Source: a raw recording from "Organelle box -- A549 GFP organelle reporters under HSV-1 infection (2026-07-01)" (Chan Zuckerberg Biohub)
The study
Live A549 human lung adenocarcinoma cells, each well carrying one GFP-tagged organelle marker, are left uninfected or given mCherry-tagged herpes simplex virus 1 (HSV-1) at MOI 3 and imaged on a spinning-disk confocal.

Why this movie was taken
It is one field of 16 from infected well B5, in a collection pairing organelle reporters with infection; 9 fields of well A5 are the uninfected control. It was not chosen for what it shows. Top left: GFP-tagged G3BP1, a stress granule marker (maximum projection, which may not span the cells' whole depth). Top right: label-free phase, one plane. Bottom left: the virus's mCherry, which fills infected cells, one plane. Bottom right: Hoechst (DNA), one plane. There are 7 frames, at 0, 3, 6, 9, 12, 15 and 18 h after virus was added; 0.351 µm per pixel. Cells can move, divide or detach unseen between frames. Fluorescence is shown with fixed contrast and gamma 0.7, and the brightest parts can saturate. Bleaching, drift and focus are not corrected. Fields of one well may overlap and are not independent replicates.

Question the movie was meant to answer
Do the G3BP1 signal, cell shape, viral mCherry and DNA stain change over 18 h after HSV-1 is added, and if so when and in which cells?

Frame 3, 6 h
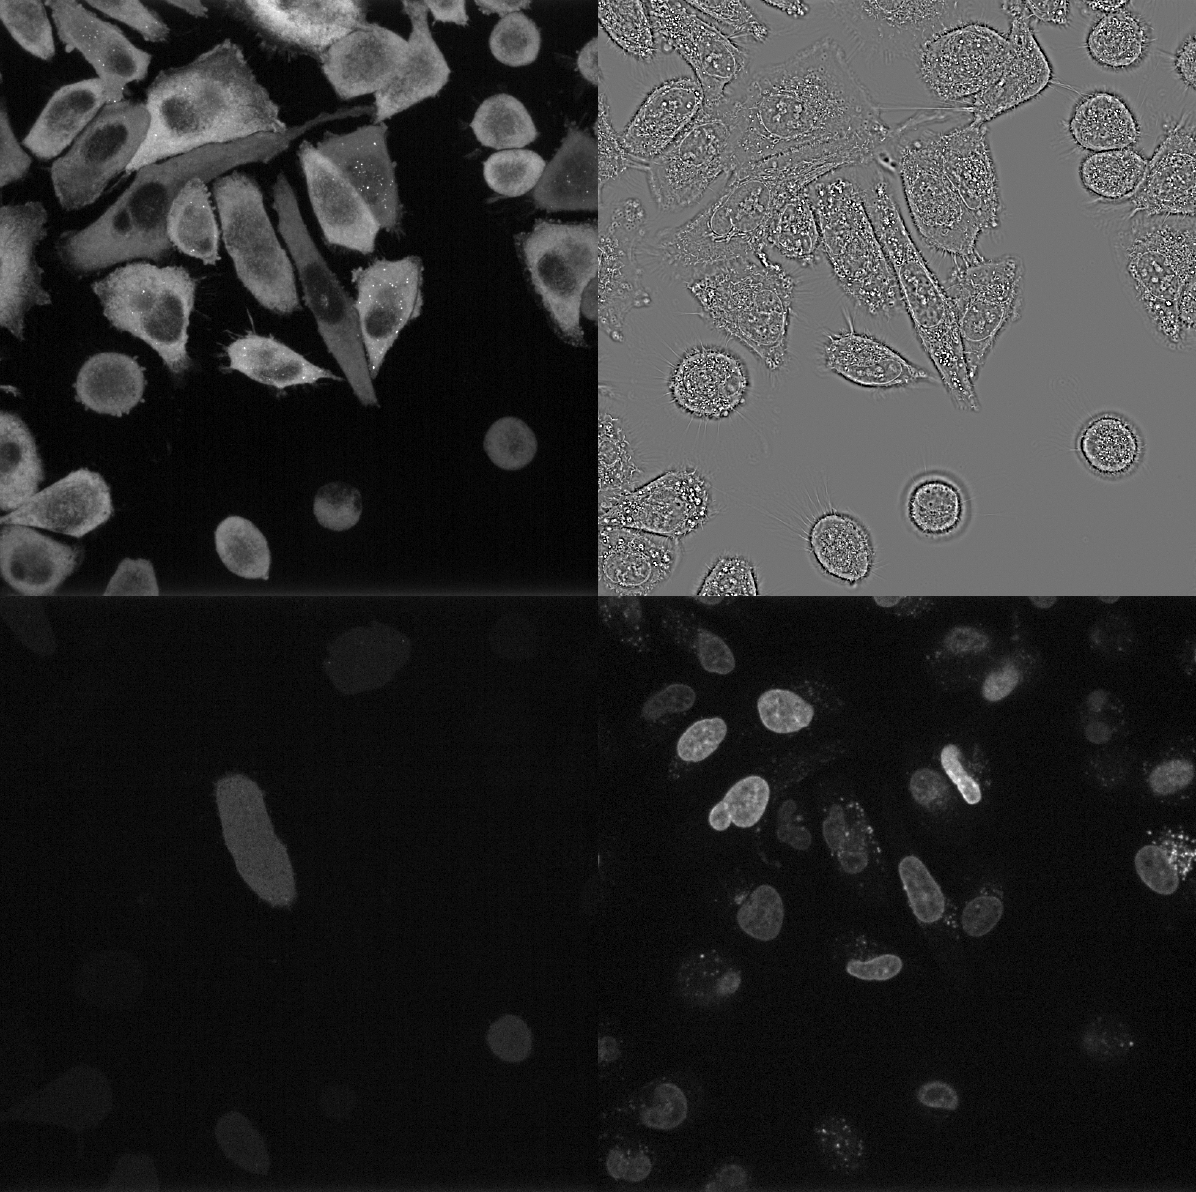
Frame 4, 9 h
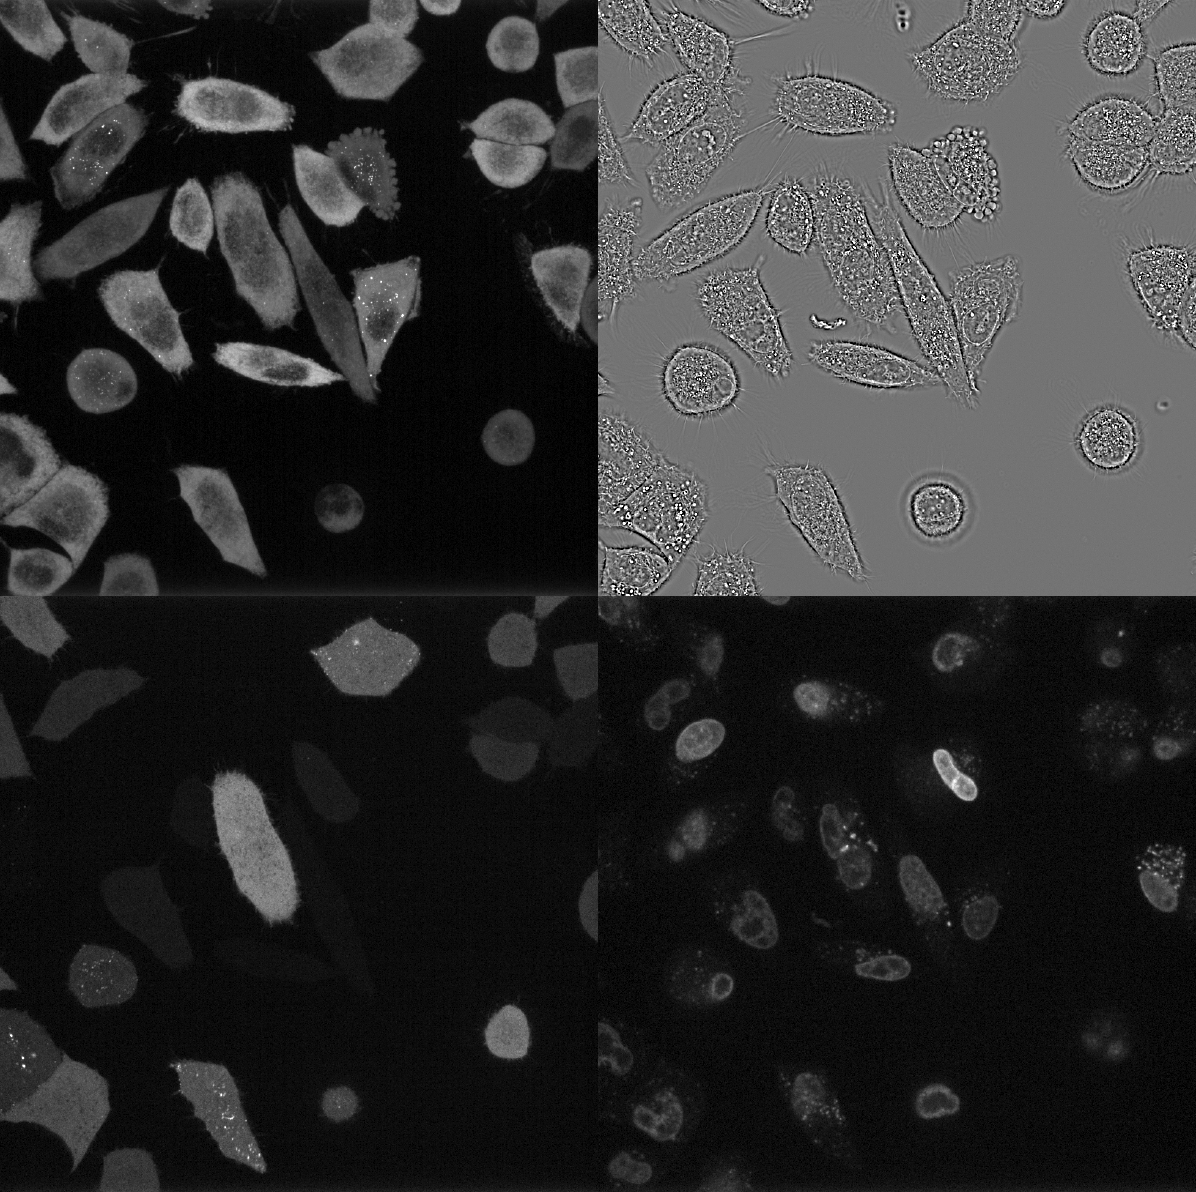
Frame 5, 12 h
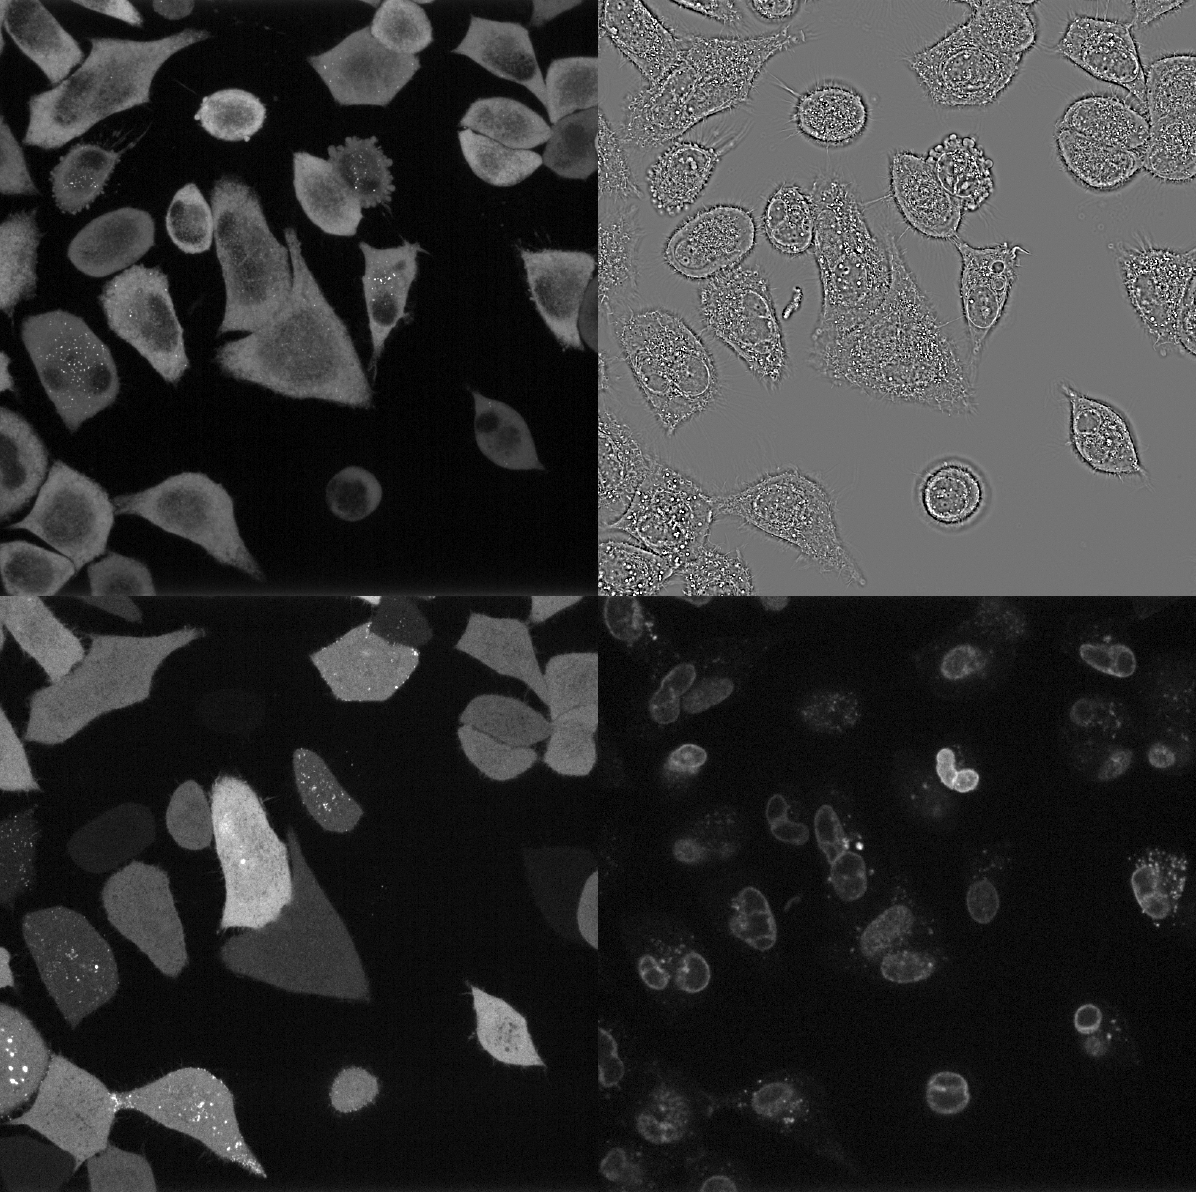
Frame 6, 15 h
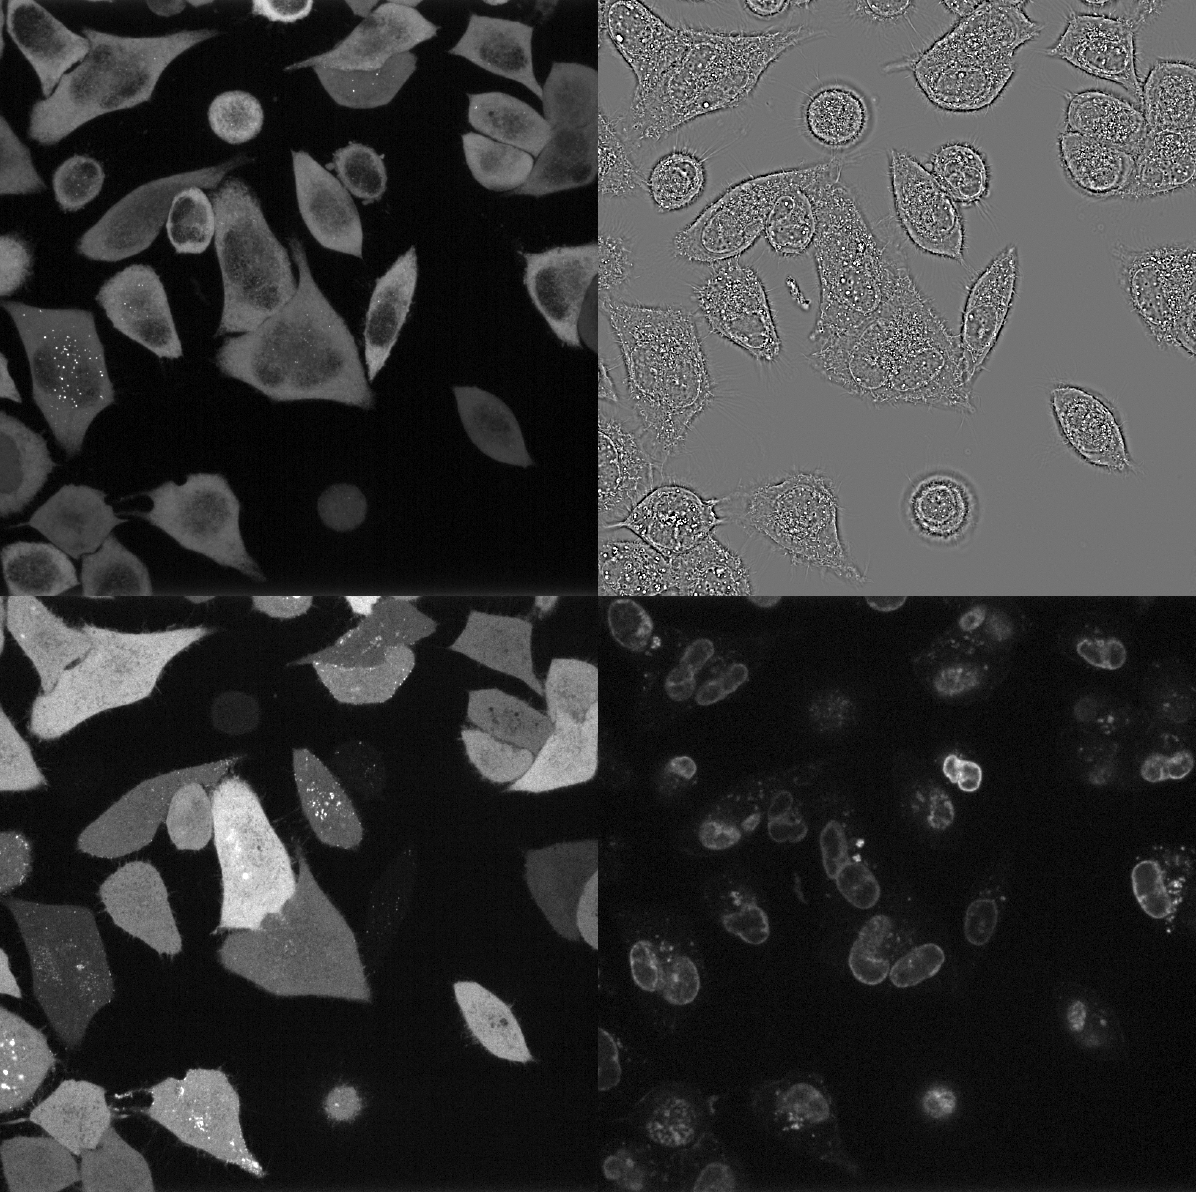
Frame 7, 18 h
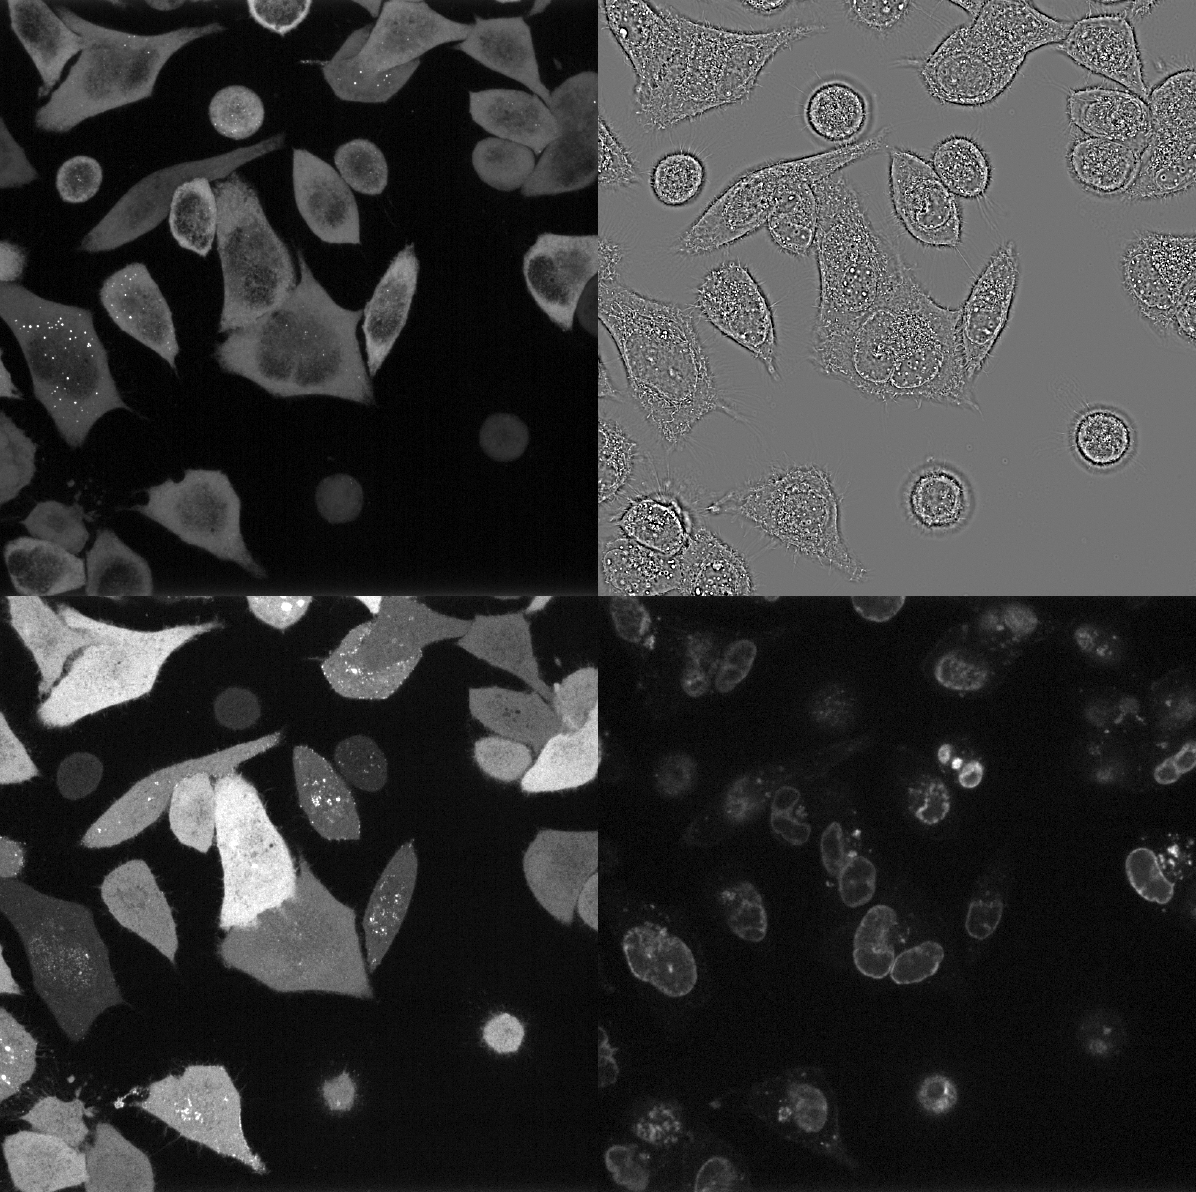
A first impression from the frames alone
A cell with persistent G3BP1 puncta has a plateau in viral mCherry while its neighbours keep brightening. Frames and notes: G3BP1 puncta appear by 9 h, multiply by 12 h and stay to 18 h. Diffuse mCherry is nearly level from 12 h while most neighbours brighten, and its mCherry specks do not coincide with the puncta. Established: HSV-1 has several activities that oppose PKR-driven translation arrest. Inference: this may be a cell where arrest escapes viral suppression and holds back viral output. A weak infection, or thinning of the cell as it spreads, could give the same plateau. It is one cell.

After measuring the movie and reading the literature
Cells with G3BP1 granules are late for virus
In four fields of one HSV-1 well, none of 11 cells flagged for G3BP1 granules at 9 h showed the viral reporter, against 49 of 97 other cells, but the originally flagged cell has both granules and reporter, so granules go with late or low reporter signal without reliably blocking it.

Two tests come first. Integrated mCherry, the reader's own refutation test, still rises 30% or more after 12 h in the flagged cell, low but within the range of matched cells (6 of 29 rise less). The tests of mechanism (translation, TIA-1, poly(A), PKR or RNase L loss) cannot be run on this dataset.

The flagged cell is real. G3BP1 puncta are absent at 6 h, appear at 9 h, and number 27, 38 and 36 at 12, 15 and 18 h, with rising contrast. Its mCherry per area is flat from 12 h (25.6, 23.7, 23.0), the smallest change among 29 matched cells, whose median is 2.4-fold. It is also spreading, and mCherry is one optical slice, so neither measure is total content. The GFP is a maximum projection; that could gather puncta but would not make them persist and grow in contrast over four frames.

Other fields make the wider pattern more interesting. Scored on GFP alone in four fields of one well, 0 of 11 flagged granule cells were mCherry-positive at 9 h, against 49 of 97 others; at 12 h, 5 of 13 against 78 of 88. Three of the 11 were not viewed, and the classifier missed the target, which was already positive. By 18 h, 7 of 8 granule cells are positive. Of 12 cells followed by hand, and picked by eye, 7 had granules first and mCherry at 15-18 h, 3 stayed negative, and 2 (the target included) had mCherry at or before granules.

Much speaks against a simple block. Granules clearly vanish around onset in only 4 of the 7; one cell lost them with no mCherry. Late granules occur in bright and rising cells. In the second plateau cell the plateau came first. At 6 h controls were flagged more often (4 of 21) than infected cells (7 of 116), though 0 of 12 and 0 of 13 were flagged at 9 and 12 h.

What is seen is an association, in these four fields, between G3BP1 condensates and late or low reporter. Untested is whether arrest delays the virus or the granules mark slow, weak or dying infections; several such cells bleb. Their identity is open: wild-type A549 given poly(I:C) form similar RNase L bodies.

The nearest opened paper reports that HSV-1 F and KOS do not accumulate stress granules while vhs-defective virus does; PKR-driven arrest is known to lower HSV-1 yield. The dataset has no paper. What may be new is the live, single-cell order of granules and reporter. Burgess and Mohr 2018, the most relevant title, could not be opened.

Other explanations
1. Weak, late or abortive infection or a sick cell, granules being bystander or consequence (about 30%; not excluded). For: several granule cells bleb persistently and one detached; a plateau preceded granules once. Against: 7 hand-followed cells later became mCherry+ and stayed attached.

2. Thinning or geometry contributes to the target's plateau (about 40%). For: area up 2.8-fold from 9 to 18 h, slice integral +30% after 12 h, diffuse GFP down 42 to 35. Against: GFP falls field-wide; it cannot explain mCherry-negative granule cells.

3. RNase L-dependent bodies rather than stress granules (a rival on identity; at least as likely as canonical granules). For: small, round, numerous G3BP1 foci; wild-type A549 form these after poly(I:C) (PMC7008361). Not testable without TIA-1, poly(A) or RNase L knockout.

4. Imaging artefact (under 5% for the target's puncta; about 10% for the cell-count association). Fixed contrast and gamma were inverted and no target pixel saturates. GFP is a maximum projection and mCherry one plane: projection can gather or hide puncta, and a rounded or high cell can sit out of the mCherry plane and look falsely negative. Against: flat granule cells are also negative, puncta persist over several frames, and GFP-matched cells still differ. Three-hour sampling can misorder events within a gap.

5. GFP-G3BP1 condensing by itself through overexpression: unlikely as sole cause, since granule cells are not brighter at 9 h (49 vs 61) and controls are unflagged at 9-15 h.

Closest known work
Nearest opened: PMC4810271 (passages), a review: stress granules do not accumulate in HSV-1 F and KOS infection, form late with vhs-defective HSV-1, and TIA-1/TIAR loss enhances HSV-1 growth. Same: granules opposed to viral output. Left as new: spontaneous granules in a minority of live cells exposed to this reporter virus, with their timing relative to the reporter.

PMC12011305 (passages): without ADAR1, HSV-1 hyperactivates PKR and eIF2a arrest cuts replication; ADAR1 depletion also raises PKR activation and lowers yield in A549. Differs: knockdown and blots, not spontaneous single-cell granules.

PMC11083458 (passages): vhs homologues, G3BP1 granules and single-cell puromycin; cites granules in vhs-knockout infection. Differs: ectopic expression.

PMC7008361 (passages): small G3BP1+ RNase L bodies in A549 after poly(I:C). Same morphology and cell line; no HSV-1 in the passages read.

PMC6052315 (Burgess and Mohr 2018, stress granules and VHS): most relevant by title; not in the open collection, not read.

PMC6570482 and PMC10374626 (not opened; openings only): HSV-1 single-cell heterogeneity; openings do not mention granules.

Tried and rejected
Per-area spot density as a field-wide score: controls scored as high or higher because texture in bright flat cells is picked up, so a per-cell count plus density rule was used. That rule was chosen after looking at these fields and misses the target at 9 h. A noise-scaled detector undercounted granules at 9 h (4 in the target). Automated tracking mislinked main (259,247) (139 to 69 units), a segmentation switch, not a plateau. Some early candidates, such as B5_1 (236,236) and (381,436), were not clear granule cells on viewing. Hand-placed discs sometimes caught or missed a cell (B5_8 (317,140) reads 0.8 at 18 h though bright in the gallery), and detector counts disagree with the eye in main (170,361) at 15 h (9 spots, gallery shows none clear). Uninfected cells segmented poorly; only one control field was viewed, at 0, 9 and 18 h.

